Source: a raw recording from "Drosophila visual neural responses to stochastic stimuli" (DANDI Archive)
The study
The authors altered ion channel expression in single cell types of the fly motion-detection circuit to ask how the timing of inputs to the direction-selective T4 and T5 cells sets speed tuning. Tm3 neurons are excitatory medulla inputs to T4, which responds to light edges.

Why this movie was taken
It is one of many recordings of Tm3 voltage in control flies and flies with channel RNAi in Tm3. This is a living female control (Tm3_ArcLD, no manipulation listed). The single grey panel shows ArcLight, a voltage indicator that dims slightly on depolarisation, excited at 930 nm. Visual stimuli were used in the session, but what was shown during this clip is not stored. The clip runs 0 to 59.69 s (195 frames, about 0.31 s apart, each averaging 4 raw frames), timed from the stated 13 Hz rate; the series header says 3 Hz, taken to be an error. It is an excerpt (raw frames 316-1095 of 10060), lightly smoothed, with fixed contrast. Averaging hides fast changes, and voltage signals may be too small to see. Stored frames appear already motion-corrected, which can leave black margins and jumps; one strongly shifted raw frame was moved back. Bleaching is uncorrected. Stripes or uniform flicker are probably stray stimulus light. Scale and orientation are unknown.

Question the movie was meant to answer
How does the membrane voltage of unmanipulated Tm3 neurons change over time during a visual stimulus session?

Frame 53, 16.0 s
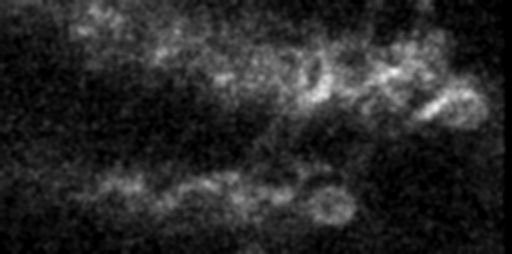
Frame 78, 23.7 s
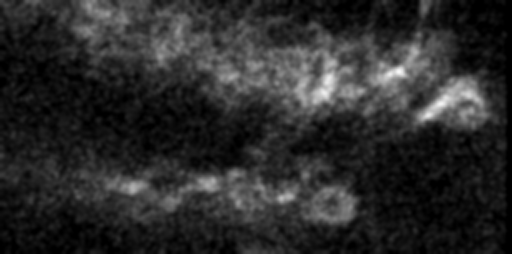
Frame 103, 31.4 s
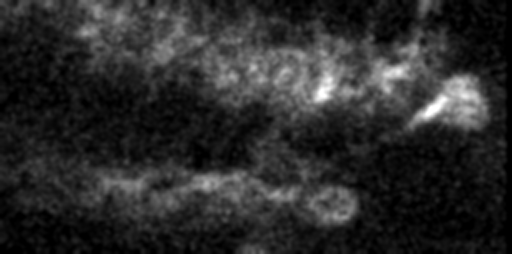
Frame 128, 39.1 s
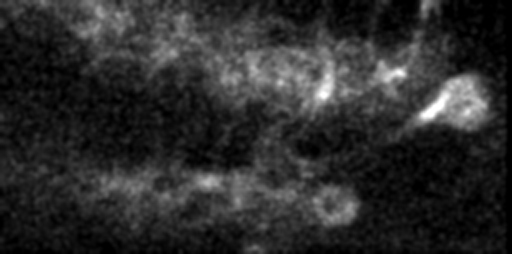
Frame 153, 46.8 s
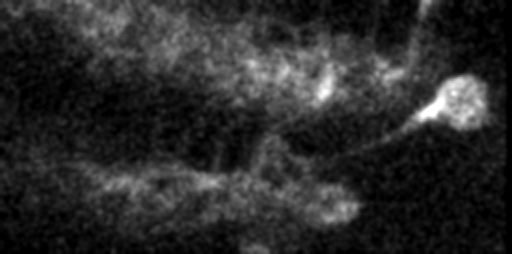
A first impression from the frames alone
A cell body sends its neurite toward the narrower layer, an unexpected route for Tm3. Seen: a rim surrounds a dim centre, and one tapering process reaches the arched processes just above the narrower layer, clearest from about 40 to 52 s. Established: Tm cell bodies lie in the medulla cortex, whereas T2 and T3 bodies lie between medulla and lobula (PMC6797552). Inference: this may be an oblique cut at the neuropil edge, a displaced Tm3 cell, or another cell type labelled by the driver. If the driver labels a second type, voltage averages that include it are not purely Tm3.

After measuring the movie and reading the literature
Side-lying cell body sends fibre between layers
In one live fly recording meant to show a single visual nerve cell type, one cell body at the side of the tissue sends a thin fibre across a dark gap to processes just above the narrower layer, and the picture cannot tell whether this is the intended cell type.

The deciding test, a z-stack with a neuropil marker, cannot be run here, so the identity of this cell stays open. The count is one cell with such a neurite, in one of six movies.

The cell itself is real. A rounded, membrane-outlined body lies beyond the right end of the broader layer and tapers into one thin neurite crossing the dim zone. The whole line beats 400 random controls per block in every block from frame 51 (p 0.005-0.022), and its far half does so from frame 81 (p 0.010-0.033), but not before. In single frames it passes in 91 of 92 frames of 81-172, but in 10 of 30 before that and 11 of 23 after. The body brightens and fades and its dim centre changes while background stays flat, so I infer slow focus drift; neither growth nor voltage need be invoked.

The neurite meets, in this plane, processes just above the narrower layer. There is no gap at the join in frames 81-172, with a small dip later. A limb from the junction toward the narrower layer holds in 8 of 8 blocks. By eye another limb climbs toward the broader layer, which would suit a cell serving both layers. That impression largely failed an unbiased test: each of its two parts passed in only 1 of 8 blocks, the last. So the first reader's description of the route stands, and my main argument against an unusual cell is weak.

Suspicion is reasonable because Tm bodies are described in cortex distal to the medulla, whereas T2 and T3 bodies lie between medulla and lobula. Still, orientation, scale and layer identity are unknown. A second ringed body and a fainter profile lie at the same end, which fits cortex wrapped round a margin and cut obliquely. I put that ordinary reading at about 0.47, a second labelled type at 0.33 and an individually displaced Tm3 at 0.12.

Could processing produce it? Averaging four frames and motion correction blur lines but would not draw an oblique one; it is visible in single clip frames and across blocks. A single optical plane can, however, make fibres at slightly different depths seem joined. The excerpt, 780 of 10,060 raw frames, catches the cell during drift and may hide the rest of it.

The five other movies show no such body, but none clearly frames a similar neuropil end. The record is silent and the paper could not be opened. PMC6797552 is the nearest opened paper; what is left as new is one unidentified cell. Nothing is claimed about the driver, the RNAi flies or Tm3 voltages in general.

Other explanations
(1) Second cell type labelled by the driver, about 0.33. For: body beside the layers and neurite reaching the narrower-layer processes first; T2/T3 bodies lie between medulla and lobula with fibre along the proximal medulla surface; off-target cells are common in driver lines generally. Against: no marker or full trace; no second example in 5 other movies, although their fields differ; driver line not known to me. 
(2) Individually displaced Tm3 body, about 0.12. For: 1 such neurite only. Against: a second body at the same end suggests regular cortex. 
(3) Other labelled cell or unresolved, about 0.08. 
(4) Projection coincidence (neurite crosses above or below the junction without joining): cuts across the above, perhaps 0.2. For: unknown axial resolution; small dip at the join in frames 173-195. Against: no gap in frames 81-172 while focus drifts. 
(5) Averaging, motion correction, excerpt or noise creating the neurite: below 0.02.

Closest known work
Nearest: PMC6797552 (opened): Tm bodies lie in the medulla cortex; T2/T3 bodies lie between medulla and lobula with a fibre along the proximal medulla surface. Same: the anatomy on which the suspicion rests. Differs: EM, no Tm3 driver image, no margin cell in the passages read. Left as new: only one unidentified cell in one live Tm3-ArcLight recording. 
PMC6338461 (opened): T4/T5 synaptic partners have bodies in cortex distal to M1, except T2. No driver image. 
PMC11446827 (opened): Tm23/Tm24 bodies lie in the distal medulla rind yet are reclassified as Li, so soma position alone does not settle type. 
PMC12119369 (opened): cell bodies generally lie outside neuropils; passages read do not describe displaced Tm3 somata. 
PMC11759409 (opened): many split-GAL4 lines keep off-target expression; general, not this line. 
PMC5435463 (opened): Tm3 as T4 input; nothing on Tm3 soma position in passages read. 
PMC13211874 (opened): no match for the Tm3 terms.

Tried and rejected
My earlier reading that the neurite feeds a fork serving both layers was narrowed: the measurement in a check took the brightest of five offsets against the darker flank, which inflates contrast (its dim-zone control also gave 0.05 over 0.03), and the unbiased repeat fails for the upper limb in 7 of 8 blocks. Ring-template search separates bodies from texture weakly. Body brightening as voltage: not supported, since shape changes and unequal changes across structures point to focus drift; stimulus times are not stored and no voltage correlation was run. An apparent cell at about (285,180) is a gap enclosed by processes. Layer assignment by comparison with other movies: undecided. Three guessed paper ids were not available. Ten searches found no report of Tm3 soma displacement or this line's off-target cells.

